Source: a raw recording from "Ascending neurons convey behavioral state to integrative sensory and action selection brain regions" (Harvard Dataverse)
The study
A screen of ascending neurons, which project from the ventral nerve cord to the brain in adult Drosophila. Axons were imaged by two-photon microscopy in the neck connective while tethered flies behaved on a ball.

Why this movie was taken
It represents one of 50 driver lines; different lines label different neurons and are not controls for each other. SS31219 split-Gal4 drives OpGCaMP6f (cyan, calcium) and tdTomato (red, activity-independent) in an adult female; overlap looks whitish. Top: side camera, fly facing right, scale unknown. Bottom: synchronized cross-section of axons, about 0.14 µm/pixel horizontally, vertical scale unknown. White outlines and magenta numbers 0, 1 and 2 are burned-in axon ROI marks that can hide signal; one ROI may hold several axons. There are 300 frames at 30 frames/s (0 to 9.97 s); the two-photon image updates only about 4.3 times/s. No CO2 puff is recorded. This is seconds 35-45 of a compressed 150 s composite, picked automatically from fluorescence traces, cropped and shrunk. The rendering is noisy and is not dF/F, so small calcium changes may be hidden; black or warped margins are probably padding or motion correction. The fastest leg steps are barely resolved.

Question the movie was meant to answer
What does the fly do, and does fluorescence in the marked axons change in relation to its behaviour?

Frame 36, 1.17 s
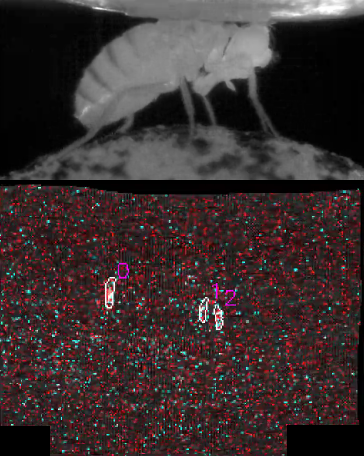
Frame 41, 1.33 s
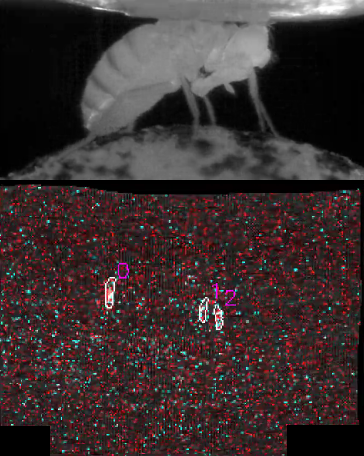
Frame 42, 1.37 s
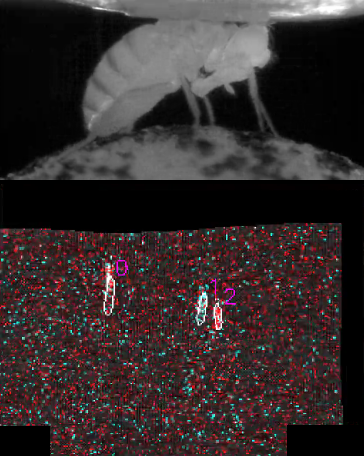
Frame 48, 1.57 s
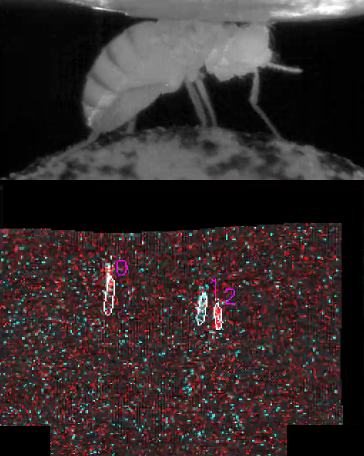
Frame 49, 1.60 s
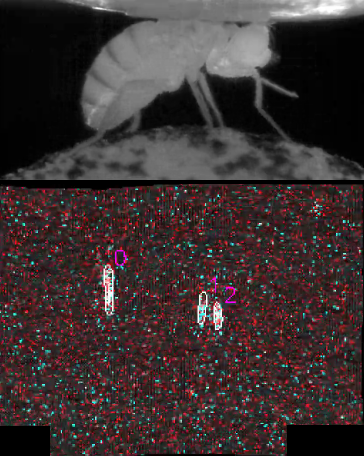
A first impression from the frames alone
Proboscis extension, downward abdominal curl and backward push run as one sequence. Frames show the fly stop, hold the proboscis out and curl her abdomen to the ball (deepest near 1.40 s). As she retracts the proboscis and begins to unbend, the ball and planted feet shift toward her head. Established: proboscis motor neurons lie in the brain, abdominal and leg motor neurons in the ventral nerve cord. Inference: near-simultaneous onset and release suggest a shared descending state, internal pressure or visceral event (defaecation, ovipositor probing, swallowing) rather than three independent acts. An earlier brief extension at 0.47 to 0.60 s accompanied the slowing. It is one episode, so coincidence remains possible.

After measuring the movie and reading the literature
Proboscis extends while the abdomen curls down
Once in ten seconds, a walking female fly paused, stuck out her mouthparts and curled her abdomen down to the ball, released both almost together and then stepped backward; none of four other flies showed the full sequence, and its parts also occur separately.

The reader's description is accurate, but the full sequence was seen once: in 1 of 5 movies. A tethered female slowed, stopped, extended her proboscis and curled her abdomen to the ball. The proboscis rose from frames 30-32 and the abdomen from frame 33; bending peaked at 60.8 degrees, against 44.8 at rest, at frame 44. Both were released from frames 45-46. The ball moved backward from frame 48, 41 px over eleven frames. Before that it crept about 5 px toward the head at frames 37-44 while the abdomen bore down, then slipped back a little; dragging by the abdomen is an inference.

The tests that would decide a shared cause, event lags across the full recording and more flies of this line against shuffled events, cannot be run on this excerpt. The cause is therefore untested.

What the available counts say is mixed. Backward motion is common: seven other bouts of at least 20 px occur here without a deep curl, one of them poorly scored, so its timing is weak evidence of a link. In three other flies, 7 of 7 proboscis movements came without a new deep bend, and one deep curl came without extension. Yet in two of those flies the abdomen had already lowered slowly at the halt, so resting posture may connect the two acts. Within the main fly, 2 of 2 extensions had some bend, but the smaller one was looser: bending followed onset by four frames, outlasted retraction, and the hind leg overlapped the outline.

My best explanation, about 40%, is a probing posture in a pause followed by an ordinary backward step. The nearest paper opened, PMC10713638, lists proboscis extension and abdominal bending in egg-laying exploration and says extension is not exclusive to it. Here the proboscis is not seen to touch the ball and no ovipositor, egg or droplet is resolved. Defaecation, resting posture, shared drive and coincidence all remain open. What is left as new is only the close overlap in one event.

A single side view can make the abdomen seem to touch the ball, and 33 ms frames limit the lags. The window was picked from fluorescence, not behaviour, so event rates are unknown. These limits would not create the movements, which are continuous over frames. The two-photon field was displaced at the peak curl, so calcium cannot be read there.

Passages of the source paper score extension and backward walking separately and do not describe the sequence.

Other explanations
1) Shared drive or hydraulic coupling of proboscis and abdomen. For: main event starts within 1-3 frames and ends within 1; 2 of 2 extensions in this fly had some bend. Against: looser timing and leg overlap in the smaller event, 7 of 7 movements in other flies without a new deep bend, 1 deep curl without extension. About 15%.
2) Resting posture: the abdomen lowers when a fly halts and extensions happen during rest. For: slow lowering at halts in SS43652 and SS29633. Against: here the curl is faster, deeper and reversed at once. About 15%.
3) Visceral event (defaecation, egg movement). For: pause and bearing-down shape. Against: nothing seen left on the ball; resolution is poor. About 15%.
4) Coincidence. For: each part is ordinary, n = 1. Against: near-simultaneous release. About 15%.
The abdomen dragging the ball could explain the 5 px creep at frames 37-44, not the main push, which starts as it lifts. A splice is unlikely.

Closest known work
Nearest: PMC10713638 (passages opened). Same: females extend the proboscis and bend the abdomen to the substrate during exploration; also abdomen curling with forward walking and dragging. Differs: egg-laying assay, proboscis touches substrate, ovipositor extruded. It says extension is not exclusive to egg laying. Left as new: only the frame-level overlap in one tethered fly without resolved ovipositor or proboscis contact; the passages read do not give it.
PMC6549446 (passages opened): labellum contact, abdominal drumming and ovipositor contact with downward bending as separate microbehaviours; differs in substrate contact.
PMC10076225 (passages opened): extension and backward walking scored separately.
PMC7710706, PMC6097840, PMC6197219, PMC7316511: abstracts in searches only, not opened; leads, not tests.

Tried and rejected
Rejected: 9.3 s proboscis-like peak (foreleg); SS42740 2.3 s peak (foreleg); dark spot as a clear droplet. The first ball trace was clipped at 15 px and replaced by a scored +/-45 px search, which can still alias on the fastest frames. SS42740 angle was corrupted by legs, tip used instead. Two-photon counts include displacement and are not calcium traces; large field shifts also occur in SS43652 without a sudden curl (3.2 s), so shift is not specific to abdominal bending. Searches on resting extension, defaecation, descending control and posture gave no direct match in titles and abstracts. My first version called the reader's interpretation not supported; it is changed to cannot tell, because other flies cannot exclude a shared cause for this event.

